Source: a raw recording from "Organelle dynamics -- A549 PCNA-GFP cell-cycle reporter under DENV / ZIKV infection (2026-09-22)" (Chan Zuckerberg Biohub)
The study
Live A549 human lung adenocarcinoma cells, endogenously tagged with PCNA-GFP, were left uninfected (well C2) or infected at MOI 5 with dengue virus (C3) or Zika virus (C4), 28 fields per condition, seeded at 70,000 cells per well. They were imaged in 3D on the mantis label-free and light-sheet microscope. The collection records the cell-cycle reporter and label-free cell structure during infection.

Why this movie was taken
It is one field of the dengue well, not chosen for what it shows and possibly uneventful. Left: PCNA-GFP (white), a reporter of DNA replication foci in S phase. Right: label-free phase of the same field, one plane. No channel reports which cells are infected. 91 frames, 30 min apart, from 3 h to 48 h after infection; virus was added before filming. 0.227 µm per pixel. Fluorescence is a projection that may not span the cells' whole depth, reduced in size, with fixed contrast and gamma 0.55; the brightest parts can saturate. No bleaching, drift or focus correction. Fields of one well can overlap, so they are not independent replicates.

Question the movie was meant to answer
How do PCNA signal and pattern, cell division, and cell shape and number change, if at all, over 3 to 48 h after dengue virus is added, and how does this compare with uninfected and Zika-infected wells?

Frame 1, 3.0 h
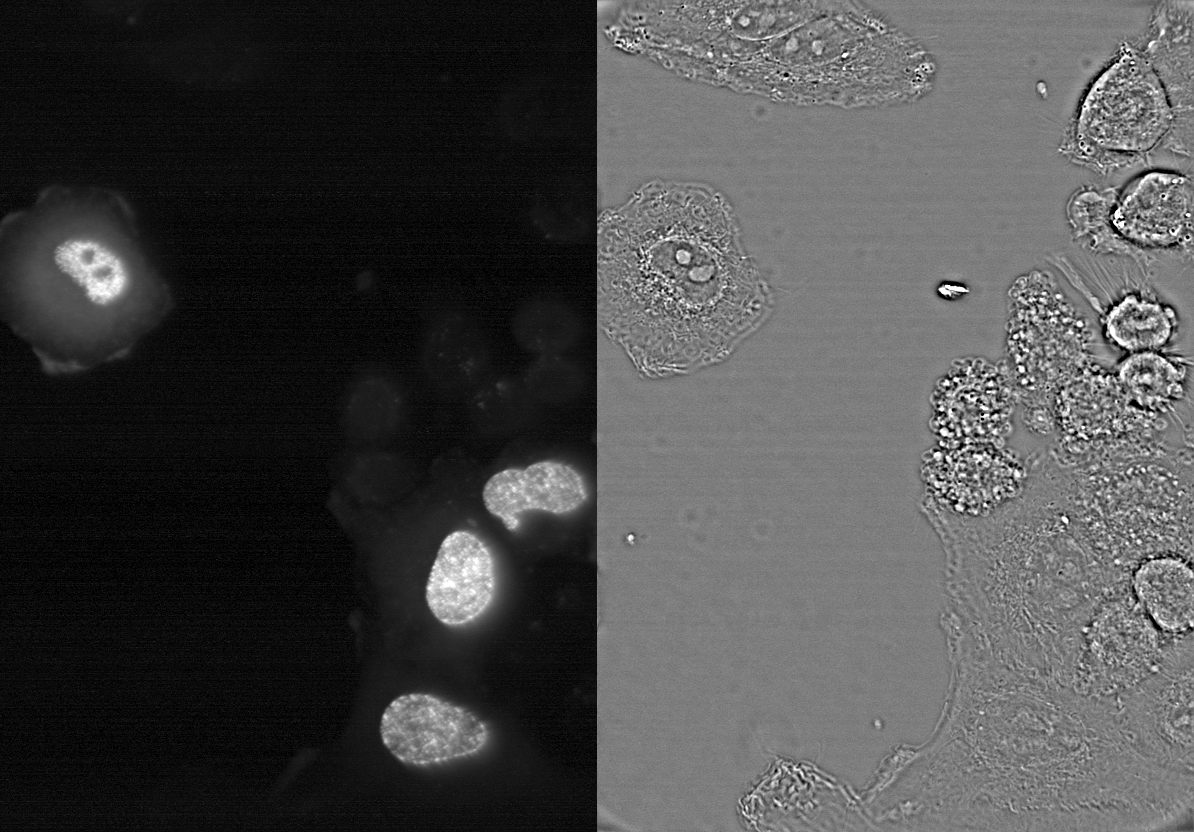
A549 cells are epithelial-like lung cancer cells that keep cycling in culture. PCNA is the sliding clamp that encircles DNA and holds polymerases on it: in G1 and G2 it is spread fairly evenly through the nucleus, in S phase it gathers at replication sites, and at mitosis it disperses when the nuclear envelope breaks down. Dengue enters by endocytosis and copies its RNA on remodelled ER membranes, so any effect on replication or division would be indirect. At 3 h infection is probably still at entry or early translation, making this close to a baseline, and infected cells cannot be identified.

The field is sparse and mixed. Three nuclei in the cell sheet are replicating DNA: PCNA forms many foci across the nucleus and along its edge, suggesting mid S phase, though one plane-less projection cannot stage them exactly. One of these nuclei is lobed with a small bud, perhaps from an earlier faulty division. The isolated spread cell also has bright, finely grained nuclear PCNA that spares the nucleoli, plus cytoplasmic signal, which fits early S phase, although late G1 cannot be excluded. Many other cells show almost no PCNA, including flat ones with clear nucleoli, so they may be quiescent or untagged. Several PCNA-dim cells, two of them a touching pair at the sheet's margin, are compact and packed with granules; they could be daughters still re-spreading after division, or stressed cells. Two small, touching round cells with retraction fibres may also be recent daughters.

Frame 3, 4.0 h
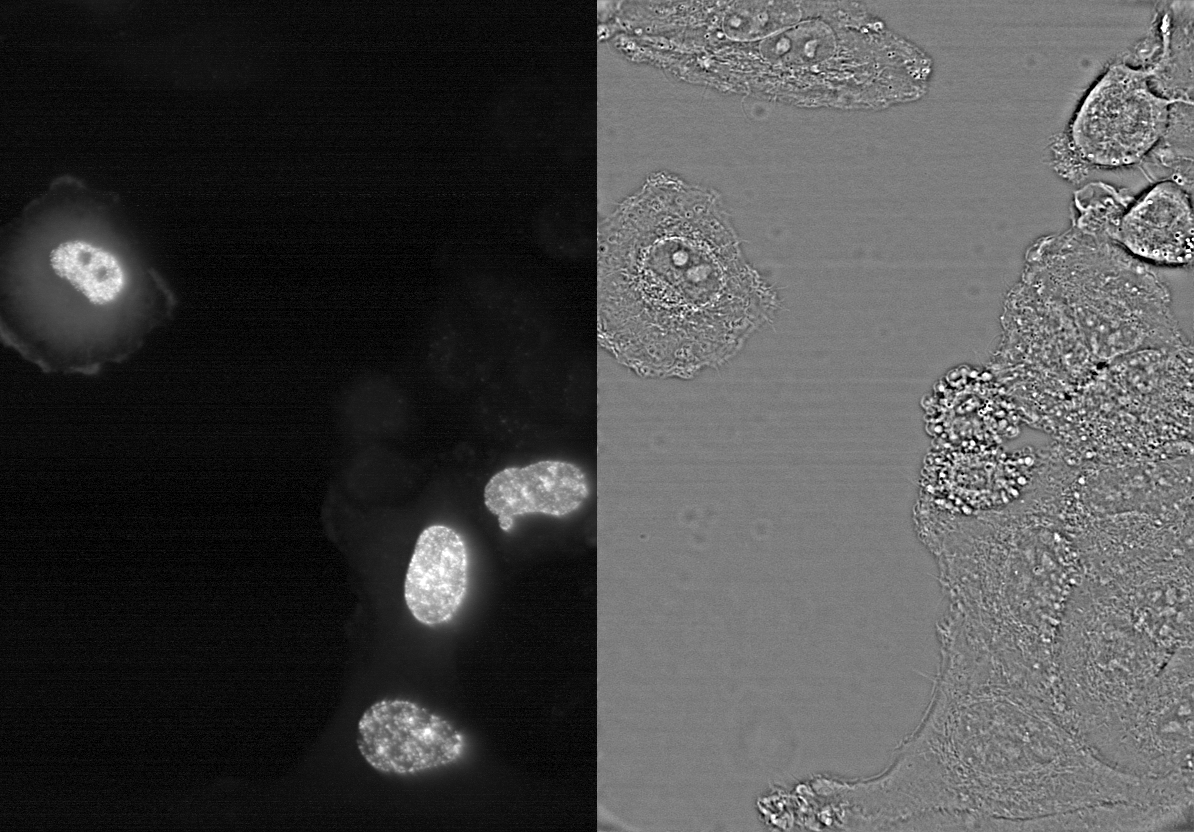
DNA replication is advancing in the three bright nuclei of the sheet, most clearly in the lowest one. Its PCNA has gone from a fine mesh to fewer, brighter foci on a darker nucleoplasm, as expected when early-firing regions finish and clamps gather on later-replicating, often heterochromatic DNA. The middle and lobed nuclei keep dense foci and bright patches, so they are still in S phase, and the lobed one retains its bud. The isolated cell's nuclear PCNA keeps the same fine grain around dark nucleoli, consistent with early S phase that changes little in an hour.

Meanwhile, PCNA-dim cells are spreading. By 3.5 h flat cytoplasm occupies the place of the two touching round cells, which fits daughters re-adhering after division, although detachment cannot be excluded. The elongated granular cell beside them also flattens into the sheet by 4 h, so a granular, compact form here can be a passing state, perhaps the end of post-mitotic re-spreading. The touching pair at the sheet's margin remains compact and granular. Nothing here points to dengue.

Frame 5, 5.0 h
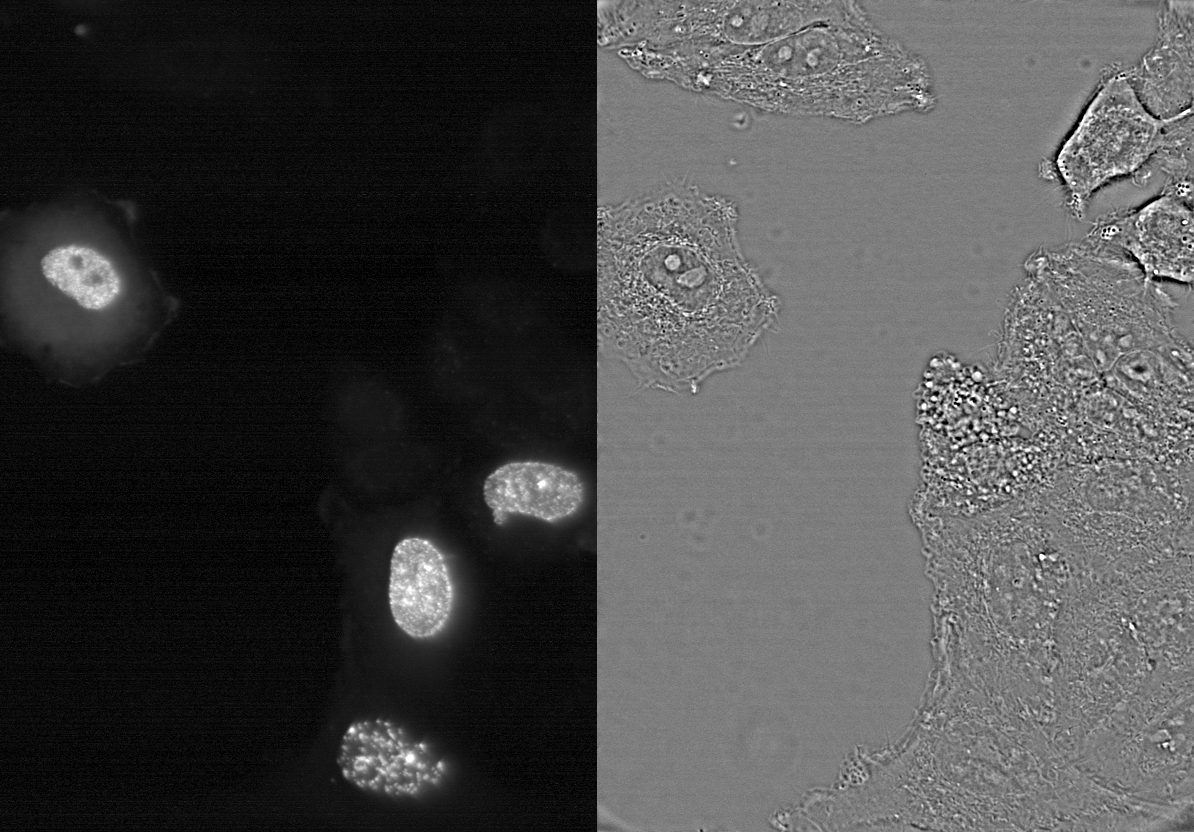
The lowest sheet nucleus has moved into what looks like late S phase. Its PCNA now sits in coarse, well-separated foci on a dark nucleoplasm, and the change builds steadily through 4.5 h, as expected when clamps concentrate on the last, probably heterochromatic, domains. The lobed nucleus follows more slowly: its broad bright patches have broken into finer points with one dominant focus, while its bud persists. The middle nucleus keeps dense foci and a beaded rim, so the three cells are not synchronised. The isolated cell's nucleus keeps its fine grain around dark nucleoli and has grown slightly since 3 h, in keeping with early S phase.

The PCNA-dim cells keep spreading. The lower of the two compact granular cells has flattened and its granules look sparser, while the upper one stays granular, a lag between neighbours that fits sister cells re-adhering at different speeds. The thick cells at the sheet's upper end have become angular, and the lower sheet margin has advanced into free space, probably by lamellipodial protrusion. No cell visibly divides, and nothing here can be attributed to dengue.

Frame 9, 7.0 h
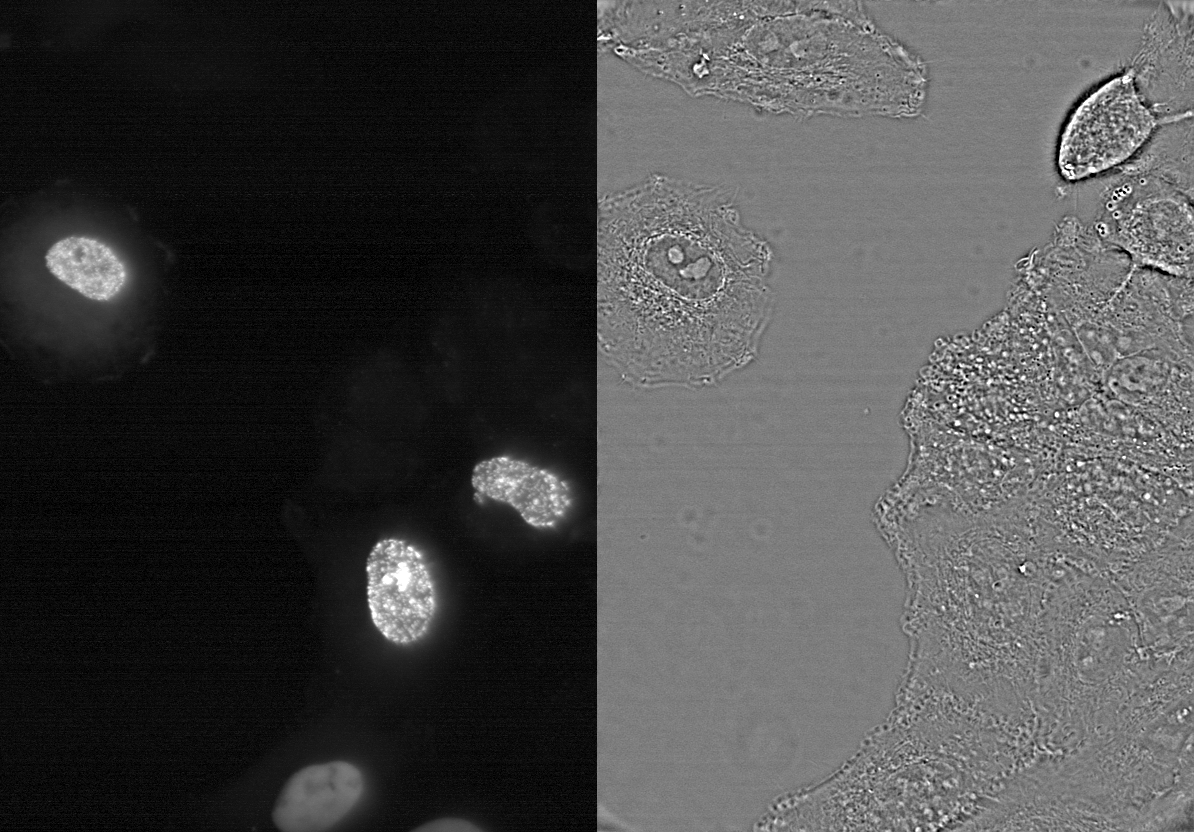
The lowest sheet cell has finished copying its DNA and entered G2. Its coarse PCNA foci are all gone by 5.5 h, leaving dimmer, even signal that spares the nucleoli and holds to 7 h. This is what clamp unloading at the end of replication produces, and it confirms the late-S reading. The whole switch fits within one 30 min gap. The middle cell is moving deeper into S phase: PCNA builds into large bright clusters in the nuclear interior from 6 h, probably on clustered heterochromatin, perhaps around nucleoli. The lobed nucleus loses its dominant focus but keeps many smaller foci. In the isolated cell the nucleus has enlarged by about a fifth since 3 h, the grains are easier to resolve and cytoplasmic PCNA is fainter, as expected when a cell progresses through early S phase and recruits the clamp.

The remaining compact granular cell flattens by 7 h, so it was not dying. The two thick cells contract and re-spread in turn, suggesting reversible actomyosin contraction; the upper, now lens-shaped, could be rounding for mitosis, but nothing confirms that. Nothing here points to a dengue-induced S-phase block.

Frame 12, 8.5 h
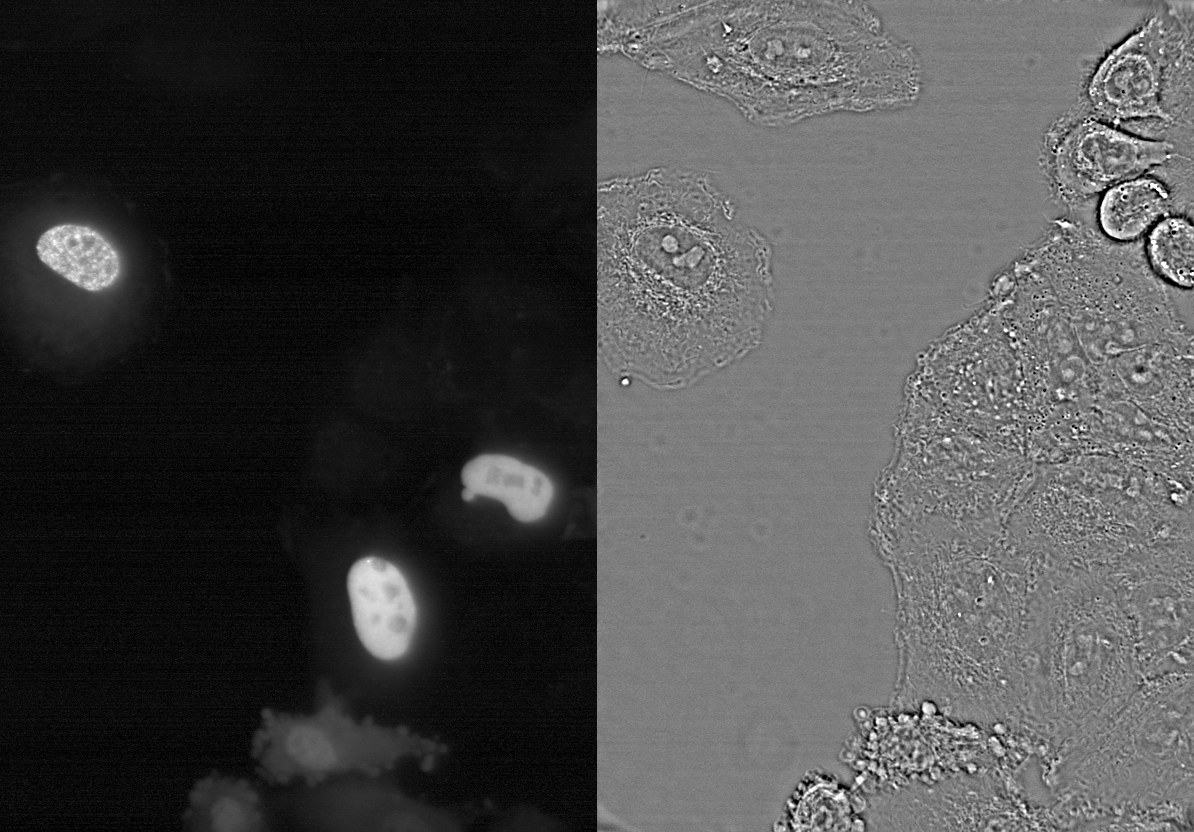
The cells are cycling briskly, with at least three divisions in this interval. The lowest sheet cell, in G2 since about 5.5 h, pulls in its edges by 7.5 h with its nucleus still intact. By 8 h it is waisted with PCNA spread throughout after nuclear envelope breakdown, and two dark bars across it are probably the separated chromosome sets of late anaphase. At 8.5 h two blebbing daughters each have a faint PCNA nucleus, as expected when reforming nuclei re-import the clamp. Another tagged cell, only partly in view below it, is rounded at 7.5 h and appears as two rounded bodies at 8 h, so it probably divides too.

Both thick PCNA-dim cells also divide: the upper is a pair by 7.5 h that re-spreads, while the lower rounds at 8 h and is a pair at 8.5 h. Their final contraction was therefore mitotic rounding, and at least these dim cells are not quiescent; they probably lack the tag or express little of it.

The middle and lobed nuclei finish S phase nearly together: coarse late foci at 8 h give way to even PCNA at 8.5 h, barring a tiny remnant in the middle nucleus. The isolated nucleus keeps many fine foci, supporting early S phase. No dengue-induced arrest is apparent in these cells, though their infection status is unknown.

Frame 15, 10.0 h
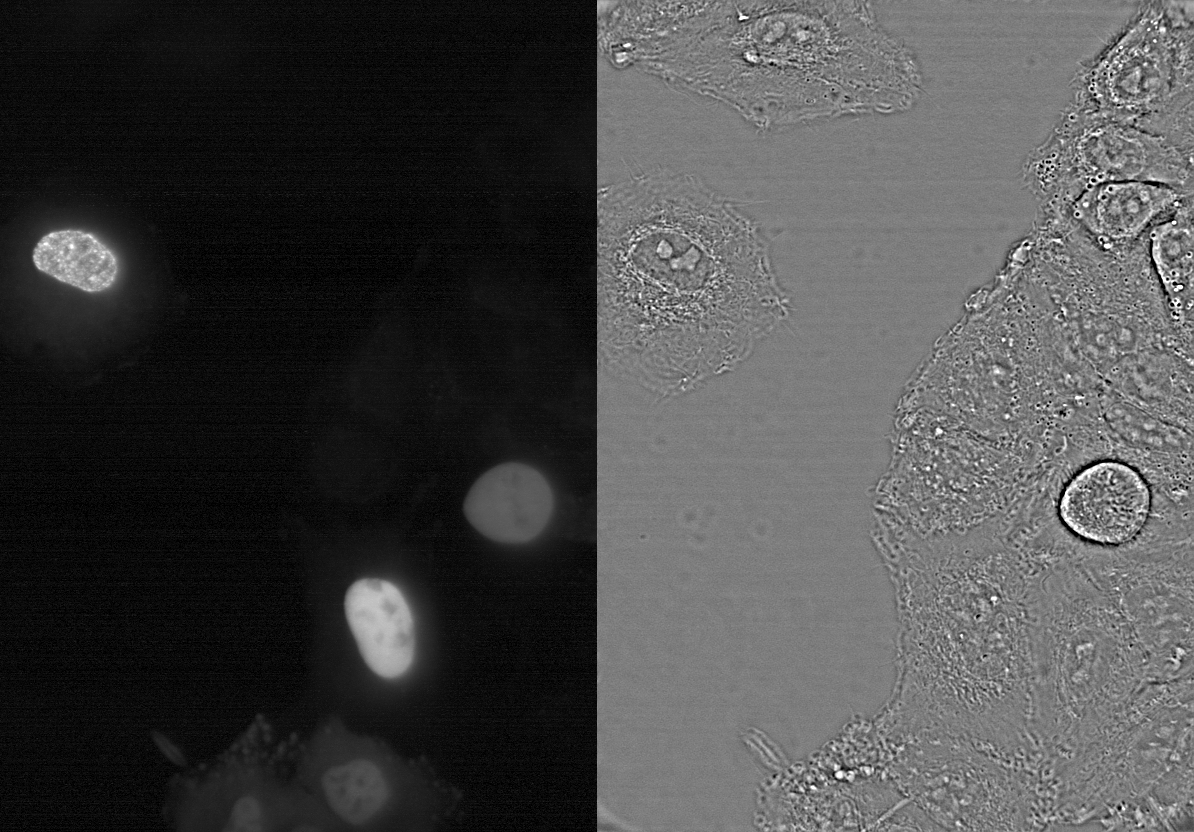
The lobed-nucleus cell completes a short G2 and enters mitosis. Its PCNA stays even and nuclear through 9.5 h, when its margins begin to draw in. By 10 h the cell is round and PCNA fills it at lower intensity, as expected when envelope breakdown releases the clamp into a larger volume. A faint darker band across it is probably condensed chromosomes aligning. G2 took roughly 1 to 2 h, so the abnormal nuclear shape and bud did not block mitotic entry; whether it segregates normally remains open.

The middle cell loses its last replication remnant by 9 h and waits in G2. The lowest cell's daughters stop most of their blebbing and flatten, while at least one nucleus enlarges and shows nucleolar gaps, marking early G1. The PCNA-dim daughters also re-spread. In the isolated cell, brighter foci and a beaded rim suggest progress toward mid S phase. No dengue-related cell-cycle block is apparent.

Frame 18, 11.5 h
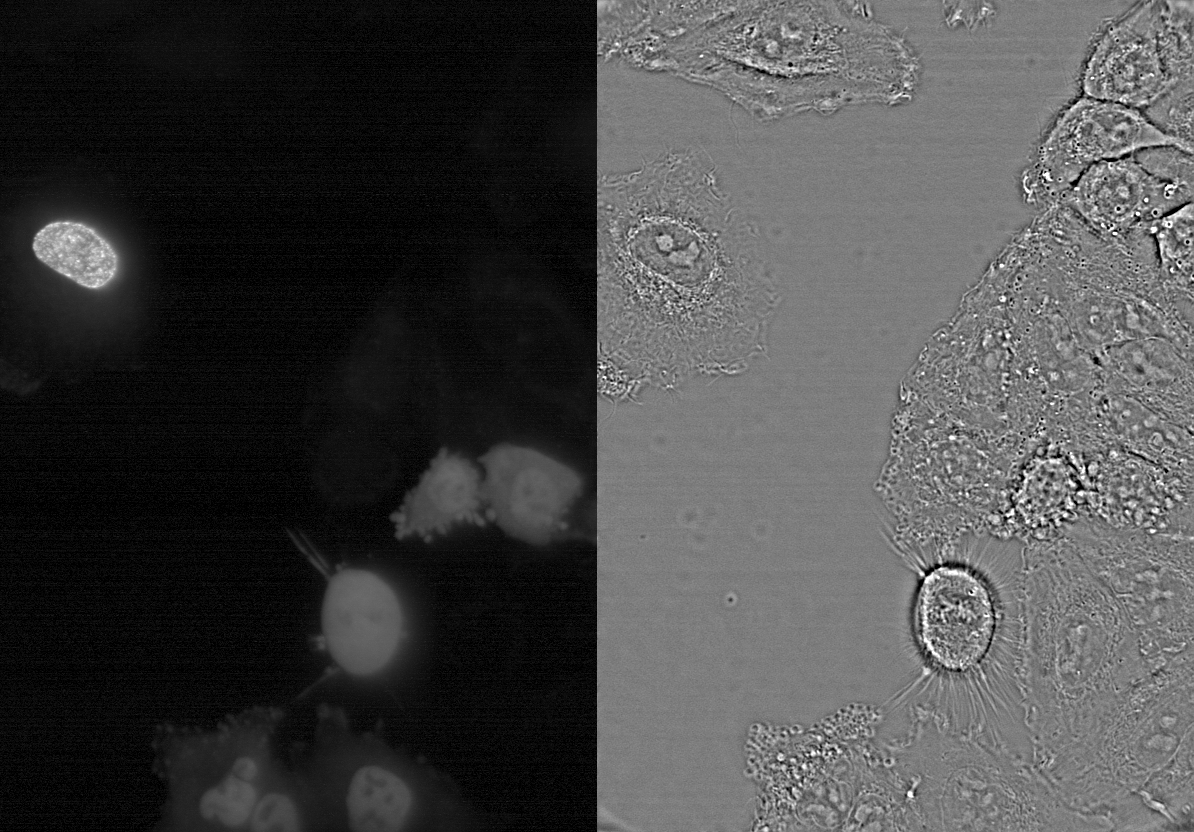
The two remaining tagged sheet cells have now reached mitosis. The lobed-nucleus cell splits between 10 and 10.5 h into two rounded daughters, which bleb vigorously by 11 h, as cortical tension and re-adhesion compete after cytokinesis. One is spreading by 11.5 h while its smaller sister still blebs, and PCNA is faintly concentrating in the new nuclei as import resumes. The division therefore completed, but equal chromosome segregation cannot be judged.

The middle cell's nucleolar gaps blur by 11 h while PCNA stays nuclear, probably prophase nucleolar disassembly. By 11.5 h it is round, held by retraction fibres, with PCNA dispersed after envelope breakdown, so its G2 lasted roughly 2 to 3 h.

Near the lowest cell's daughters, one nucleus looks lobed with a separate PCNA-positive body alongside, perhaps from missegregation, although the second body could be a neighbour's nucleus, since another tagged cell lay just below and probably divided at about 8 h. The isolated nucleus remains in S phase, full of foci with a bright rim. Dengue is not visibly preventing mitotic entry or division here.

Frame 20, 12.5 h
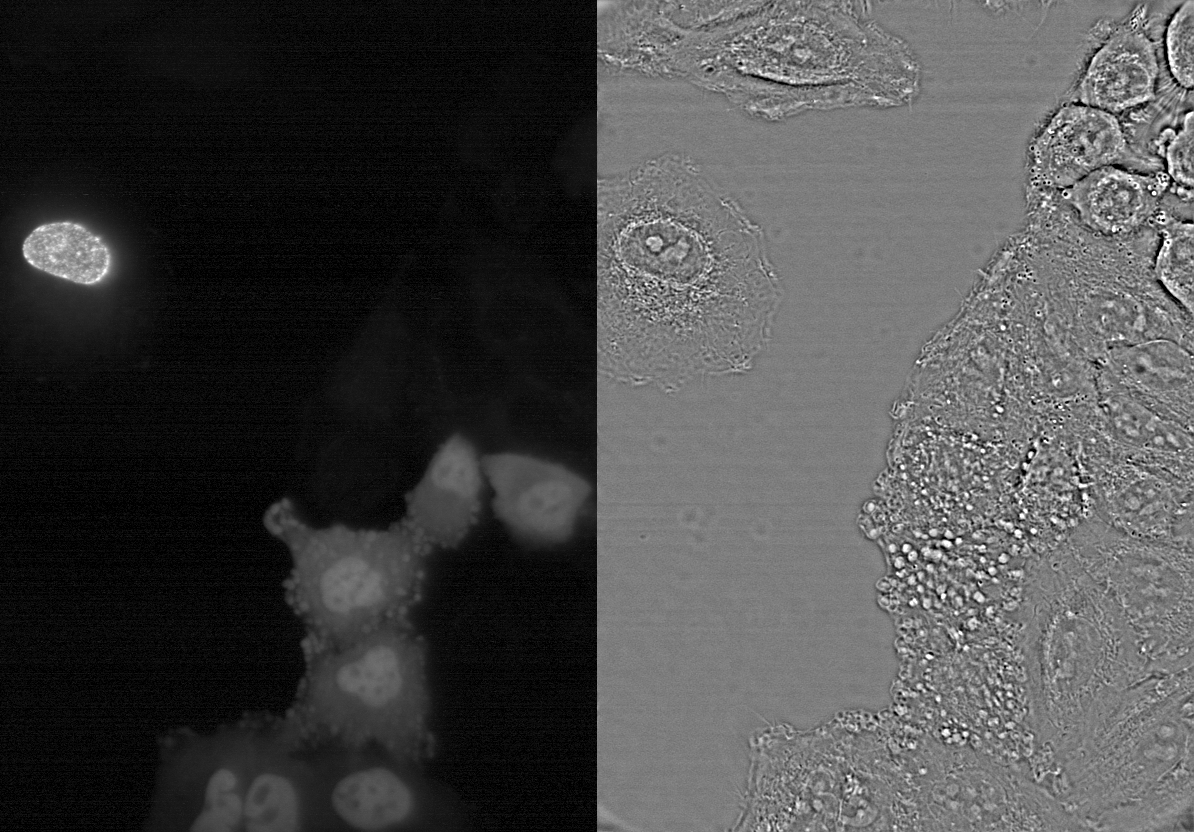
The middle sheet cell has completed mitosis, so all three initially replicating sheet cells have now divided. At 11.5 h its PCNA spared a faint band across the cell, probably chromosomes on the metaphase plate; by 12 h two daughters lie on either side of that plane, blebbing heavily with PCNA still mostly diffuse. By 12.5 h both are flattening and PCNA fills nuclei with dark gaps, probably reforming nucleoli, so the rebuilt envelopes are importing the clamp. The lower nucleus is indented, which is common just after mitosis.

The lobed-nucleus cell's daughters have nearly stopped blebbing and each shows one main nucleus, with no obvious missegregation. Below them, the curved nucleus and its neighbour are now clearly separate and similar in size, making a small missegregated fragment less likely, though a binucleate daughter remains possible.

The isolated cell stays in S phase with many foci and a beaded rim. Cells at the sheet's upper end become more compact but keep visible nuclei, suggesting contraction rather than mitosis. No effect of dengue is evident.

